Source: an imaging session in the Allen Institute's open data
# Cells that answer a picture after it has gone: excitatory neurons in V1 and LM of a well-trained mouse

A picture flashes for a quarter of a second, and the screen turns grey for half a second. In this mouse, more than a third of the excitatory neurons that followed the flashes did their firing during the grey. They were selective about it. One cell in primary visual cortex nearly tripled its brightness in the gaps after one picture and barely stirred after the other seven, although the gaps all looked the same. Together, such cells kept the identity of a vanished picture readable through the gap, and a weaker trace in the population lasted more than a second.

That trace was fragile. These cells nearly fell silent when the mouse stopped to drink, and the ordinary visual response fell by more than half along with them. The animal's own activity over a few seconds could matter more than whether the picture was new or repeated.

## The circuit and the task

Primary visual cortex (V1) is the main cortical target of the visual thalamus. The neighbouring lateromedial area (LM) receives much of its input from V1 and projects back to it. Excitatory neurons in both areas carried the calcium indicator GCaMP6f, which brightens when a cell fires. They were imaged together, about 11 times a second, at four depths per area between 75 and 363 µm. This spans roughly the top of layer 2 to layer 4 or upper layer 5. After 48 probable duplicates were set aside, 444 cells remained, 255 in V1 and 189 in LM.

The mouse, a 160-day-old male, was head-fixed on a running wheel and watched one of eight natural pictures repeat every 0.75 s for an hour. It earned water by licking within 0.75 s of a change of picture. Licking early postponed the change, and 570 of 786 trials ended that way. It had seen these pictures in 33 earlier sessions. Occasionally a flash was omitted, which it had met in only one earlier session. It ran for 86% of the task. All measurements below come from this one session, and response ratios are medians across cells.

## 1. Three groups of cells divide up the cycle

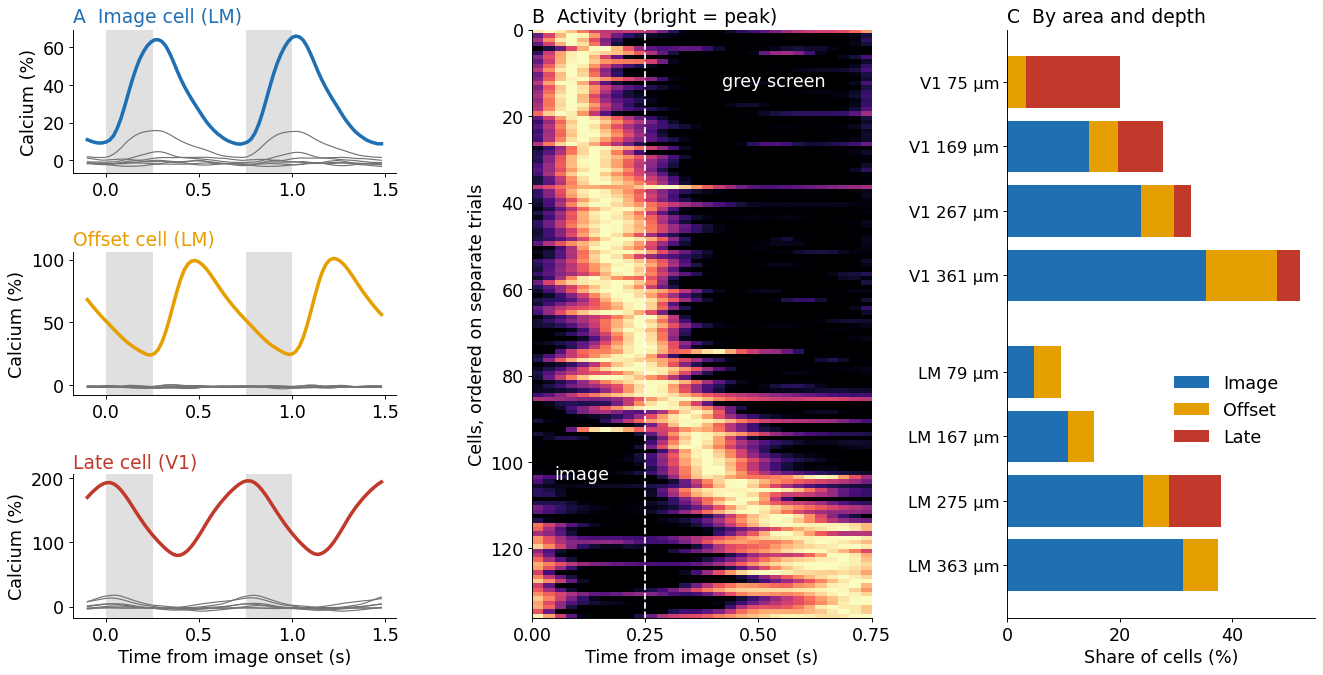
*A: three cells, with the preferred picture in colour and the other seven in grey; shading marks the flashes. B: activity of all responsive cells, with the slow decay of calcium removed. C: where they lay.*

Of the 444 cells, 136 (31%) gave a repeatable response that raised their fluorescence by at least 10%. At most one did so with scrambled flash times. Many of the rest were capable of seeing: 125 of those 308 cells responded reliably to a film shown afterwards.

Eighty-six responsive cells peaked during the picture or just as it ended; call them image cells. Another 26, the offset cells, peaked in the first half of the grey gap. The remaining 24, the late cells, peaked in its second half. Offset and late cells together are the gap cells. The boundaries are conveniences within a continuous sequence, but each cell held its place in it, with a rank correlation of 0.93 between separate halves of the trials.

Gap responses were as large as image responses, with typical peaks of 22–25% in all three groups. They were typically ten times larger in the cell than in the surrounding mesh of axons and dendrites, the neuropil. And 48 of the 50 gap cells distinguished between pictures. Selectivity loosened with time: the second-best picture drew 15% of the best response in image cells, 38% in offset cells and 46% in late cells.

Grey alone did not drive the late cells. During minutes of blank screen before and after the task, with the mouse still running, their activity was only 6% of its level in their preferred gaps. They needed a picture to have just ended.

Offset cells may simply respond to the local brightening or darkening that occurs when a picture turns grey. Late cells need something slower. Rebound from picture-specific inhibition is one candidate, and a lingering afterimage from the retina is another. In auditory cortex, recurrent connections can account for extended responses after a sound ends (Bondanelli and colleagues, eLife, 2021). This recording cannot choose among these.

## 2. The gap holds the picture's identity in a different pattern

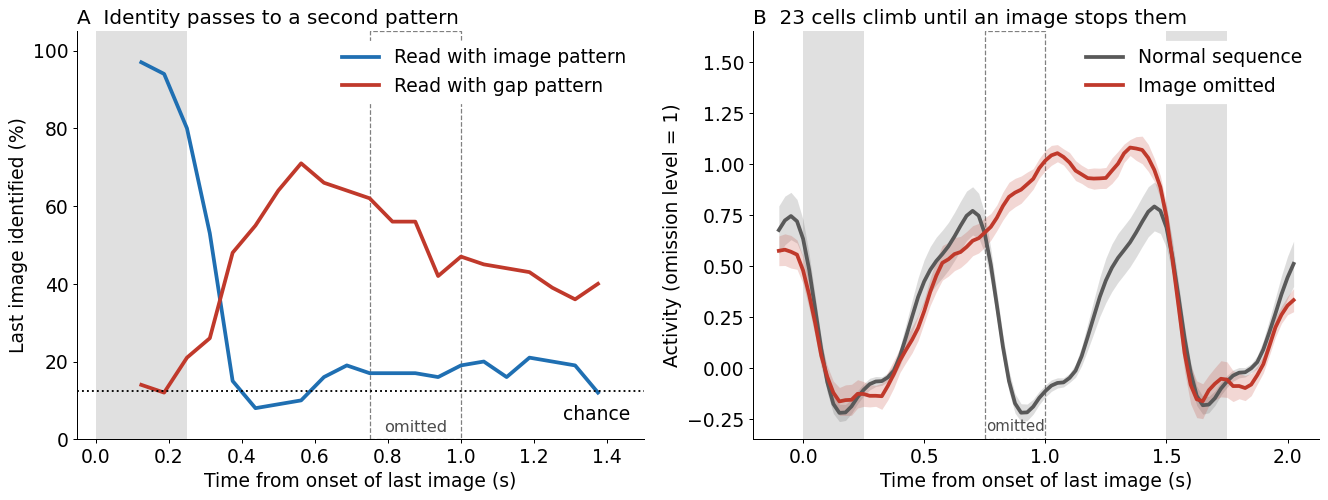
*A: how often the last picture could be identified from the population around an omitted flash. B: the cells that became more active during omissions.*

While a repeated picture was on, population activity identified it on 99% of held-out flashes, against a chance level of 12.5%. In the second half of the gap, it still did so on 66%. The 50 gap cells alone reached 60%. Running, pupil size, gaze and brain movement together stayed below 20%.

The gap pattern was not simply a fading copy of the image pattern. A readout built on image responses fell to near chance in the gap, or to about a third by a second estimate of firing. The handover between the two patterns came about 0.1 s after the picture disappeared.

When a flash was omitted, offset cells fell silent but late cells kept about 80% of their activity. The population still named a repeated picture on 39% of trials 1 to 1.25 s after the screen had gone grey, against at most 18% with shuffled labels. By then the trace was widely spread, and the other cells carried it at least as well as the gap cells.

Omissions raised activity in 23 cells (5%), including 11 of the late cells. Nine lay in a single LM plane at 275 µm. As a group they had already climbed to about two thirds of their eventual level when the missing picture was due, though a few had barely begun. They climbed for another quarter second, levelled off, and shut down within about 0.1 s of the picture's return. Running speed did not change during the omission. Image cells as a group gave no response to their missing picture.

The omission response therefore looks like a ramp that nothing interrupted, and it needs no signal of surprise. Electrical recordings in this task led to the same conclusion, but found little picture identity during omissions (Nitzan and Buzsáki, Science Advances, 2025). Such ramps are prominent in VIP inhibitory neurons once pictures are familiar, and were reported to be rare in excitatory cells (Garrett and colleagues, eLife, 2020). VIP cells inhibit other inhibitory cells. One guess is that their ramp opens a gate, while picture-specific input decides which excitatory cells pass through it.

Nothing here shows that the mouse used this trace. It slowed sharply at 94% of changes that followed a correctly read gap and at 90% of those that followed a misread one. Earlier work favoured depressed synapses over persistent firing as the memory in this task (Hu and colleagues, PLoS Computational Biology, 2021). These cells show that a firing trace is also available.

## 3. Image cells are scarce near the surface, and neighbours share little

Responsive cells made up 20% of the population above 200 µm and 38% below it, although quiet cells are more easily overlooked in the blurrier deep planes. The difference lay mostly in image cells. They were 10% of upper V1 cells and 28% of lower ones, and 9% and 25% in LM. This would fit strong feedforward drive to the middle layers and tighter inhibitory control above them.

In V1, gap cells were about equally common at both levels (15% and 11%). They therefore made up 16 of the 27 responsive cells in the upper two planes, against 17 of 58 in the lower two. That lean is only suggestive, because it rests largely on the 75 µm plane (p = 0.18 without it). All six responsive cells there were gap cells, but only four were clear cell bodies. In LM, a third of responsive cells were gap cells at both levels.

Horizontal distance predicted almost nothing. V1 cells 35–100 µm apart preferred the same picture in 11% of pairs, and cells more than 200 µm apart in 13%. In LM the figures were 12% and 10%.

Gap cells that preferred the same picture fluctuated weakly together from flash to flash, with mean correlations of 0.08 within an area and 0.05 between V1 and LM. Their correlation with image cells preferring that picture was 0.01 or less. This gives no sign of a relay from image cells to gap cells, but is a weak test, since like-tuned image cells barely correlated with one another (0.03).

## 4. Stopping to drink turns both codes down for about four seconds

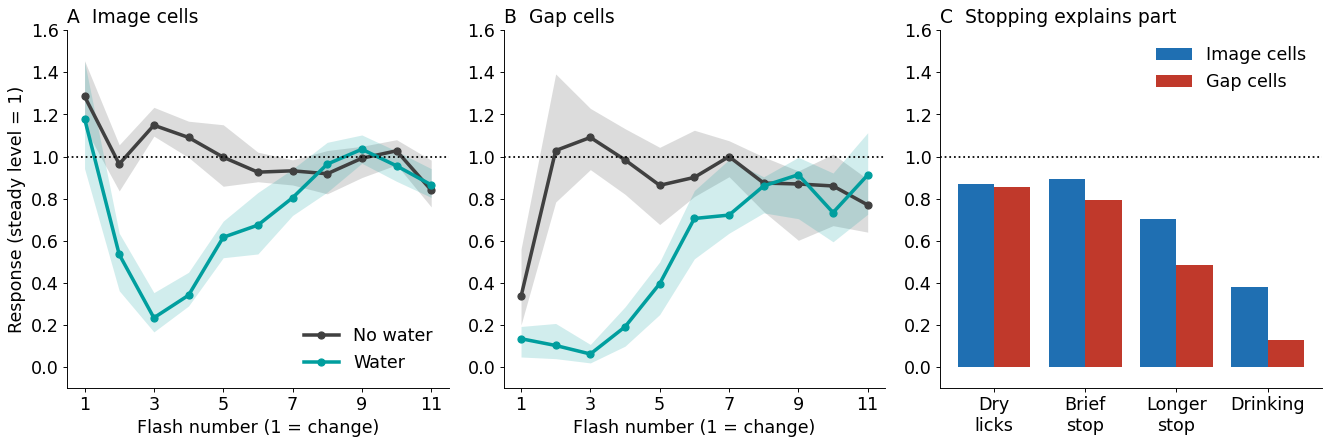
*A and B: responses to the preferred picture after changes that did or did not bring water. The steady level is the response from the ninth flash onward. C: other pauses and licks, compared with drinking.*

Averaged over all changes, gap cells seemed to build up slowly over six or so repeats, as if learning the new picture. That impression was largely produced by the pauses to drink.

After changes that brought no water, gap cells were near full strength by the second flash, and image cells held steady. After the 83 changes that brought water (five of them free rewards), image cells fell to 38% of their steady response over the second to fourth flashes. Gap cells fell to 13%. The fall was nearly universal, affecting 82 of 86 image cells and 47 of 50 gap cells, and it appeared in both areas. Responses were back by the eighth flash, about five seconds after the change.

The population lost information too. Identification of the picture on the screen dropped from virtually 100% to 70%, and identification in the gap from about 60% to under a third. Only two cells clearly became more active.

The mouse was not closing its eye or looking away. Image cells were equally reduced on flashes with the eye fully open (40%) or with gaze in its usual place (38%). Resting cell brightness changed by about 1%, which argues against cells slipping out of focus. The neuropil's response also shrank, by about 40%.

Stopping explains at least part of the effect, since the mouse stood still to drink. Brief stops without water left image cells at 89% and gap cells at 79%. The 22 flashes that fell in longer dry stops gave 70% and 48%. Once the mouse was running again, responses were back to about 80% even while it still licked. It almost never stood still for three seconds without water, so reward and prolonged stillness cannot be separated.

Running is well known to raise the gain of mouse visual cortex, partly through acetylcholine and VIP cells. Withdrawal of that support is a plausible mechanism, and the pupil was 4% narrower during drinking. Gap cells may suffer most because they have no picture on the screen to push them over threshold.

## 5. LM cells adapt more than V1 cells, and rise sooner

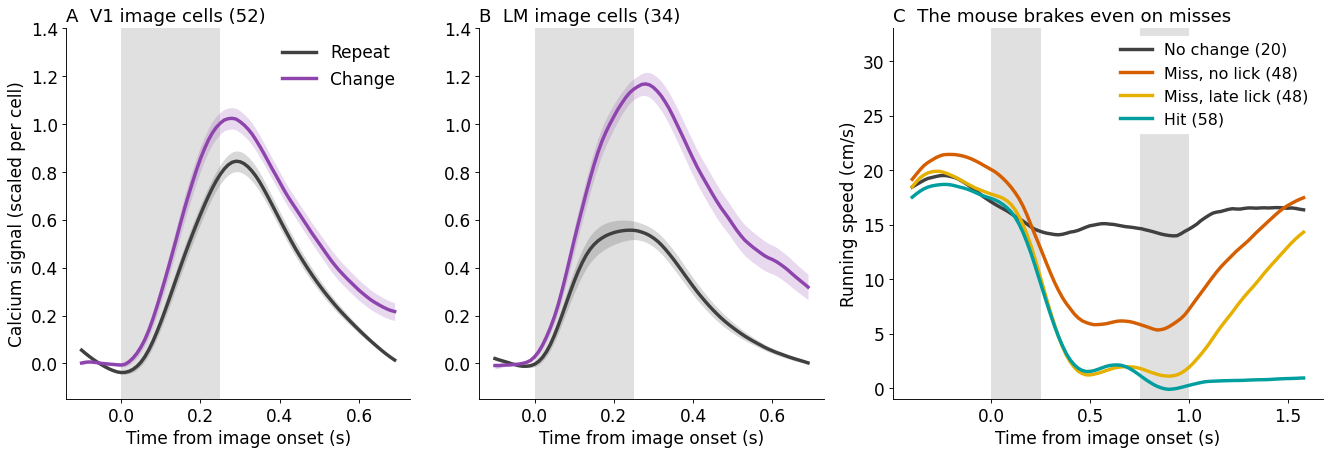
*A and B: image-cell responses to the preferred picture when it was newly changed or long repeated. C: running speed on trials that began with the mouse running, with trial counts.*

A changed picture raised calcium 2.1 times as much as a long-repeated one in LM image cells, but only 1.3 times as much in V1. The size of these ratios depends on the measure. Allowing for calcium left over from earlier flashes gives 1.8 and 1.0, while counting only large transients gives 4.2 and 2.3. LM exceeded V1 each time, and the difference survived matching cells for preferred picture (p < 0.001). But 21 of the 34 LM cells lay in the 275 µm plane, and the five deepest behaved like V1 cells. Adaptation was essentially complete by the second flash.

These image cells understate adaptation in the tissue as a whole, because they were recognised mainly by their responses to repeats. The neuropil responded about 3.5 times as strongly to changes in three of the four planes of each area, so it showed no general excess in LM. Fourteen further cells, otherwise counted as unresponsive, answered changes. Synapses that depress with use, acting again at each cortical stage, could explain both the one-step drop and its greater size in LM cells.

Most gap cells went the other way. In the first gap after an unrewarded change they reached only a third of their steady level, although recognising them on repeats favours this result. Some of the drop accompanies the mouse's braking, which on repeated pictures lowered them to 63%. Changes still suppressed them more than braking alone did. The strong volley evoked by a change may recruit inhibition that outlasts it.

The order of the two areas was unexpected. On repeats, LM image cells reached half their peak at about 95 ms and V1 cells at about 150 ms (p = 0.001). The neuropil showed the same order, and timing differences between imaging planes did not explain it. It need not mean that LM is driven first, and the two patches may have viewed different parts of the pictures. On changes the lead shrank to about 25 ms. Adaptation seems to trim the later part of the LM response, leaving a brief early burst that reaches its smaller peak sooner.

## 6. Most misses were changes that the mouse had noticed

By its licks this mouse performed poorly, with hits on 78 of 185 changes (42%) and false alarms on 7 of 26 no-change trials. Its legs gave a different account. When it was running beforehand, it braked to less than a third of its speed on 92% of changes, including 84 of 96 misses. It braked on about 30% of no-change trials and ordinary repeats.

When it braked, speed halved at 0.26–0.27 s after the change, whether the trial ended in a hit or a miss. The lick came much later, at a median of 0.56 s on hits. On 48 misses the mouse licked just too late, within about half a second of the deadline.

Image cells did not distinguish these outcomes. Relative to their average change response, they gave 1.05 on hits, 1.08 on late licks and 1.01 when the mouse braked without licking. Only the 12 changes with no braking, seven of them to one picture, drew a weaker response, 0.82, and that difference was borderline (p = 0.05). Most misses therefore probably arose after vision, in the slow passage from stopping to licking.

The mouse also braked on 74% of pictures that returned after an omission, but on only 21% of omissions themselves. Image cells responded 18% more strongly to those returning pictures. This fits the proposal of Hu and colleagues that recovery from adaptation can be mistaken for a change. It is not the whole account, because false braking on ordinary repeats came with no extra response in image cells.

## 7. The responses do not wear out

Through unbroken runs of 30 or more flashes, image cells changed by only 2% between flashes 7–14 and those beyond the twentieth. Gap cells grew by 23%, with 38 of 50 increasing. This comparison includes only flashes when the mouse kept running, and it starts after most of the recovery from drinking. A modest slow build-up therefore seems real. It would suit an aftereffect that accumulates with exposure to one picture.

From the first to the last third of the hour, gap responses in the deeper planes roughly doubled. Deep image cells and the upper planes showed no reliable change. This is weak evidence for plasticity. Over the same hour the deep planes brightened by 4–8%, the upper planes dimmed by 4–10% and the pupil widened by 6%, so optical drift or arousal could be responsible.

## What this suggests

In this mouse, a familiar picture evoked two successive patterns in largely separate excitatory cells. The first reported what was on the screen, and in LM it strongly favoured change. The second reported what had just been there, mostly favoured repetition, and depended heavily on the animal's state. Whether training created the second pattern is unknown. The test would be to follow the same gap cells with unfamiliar pictures, and with gaps of unpredictable length.

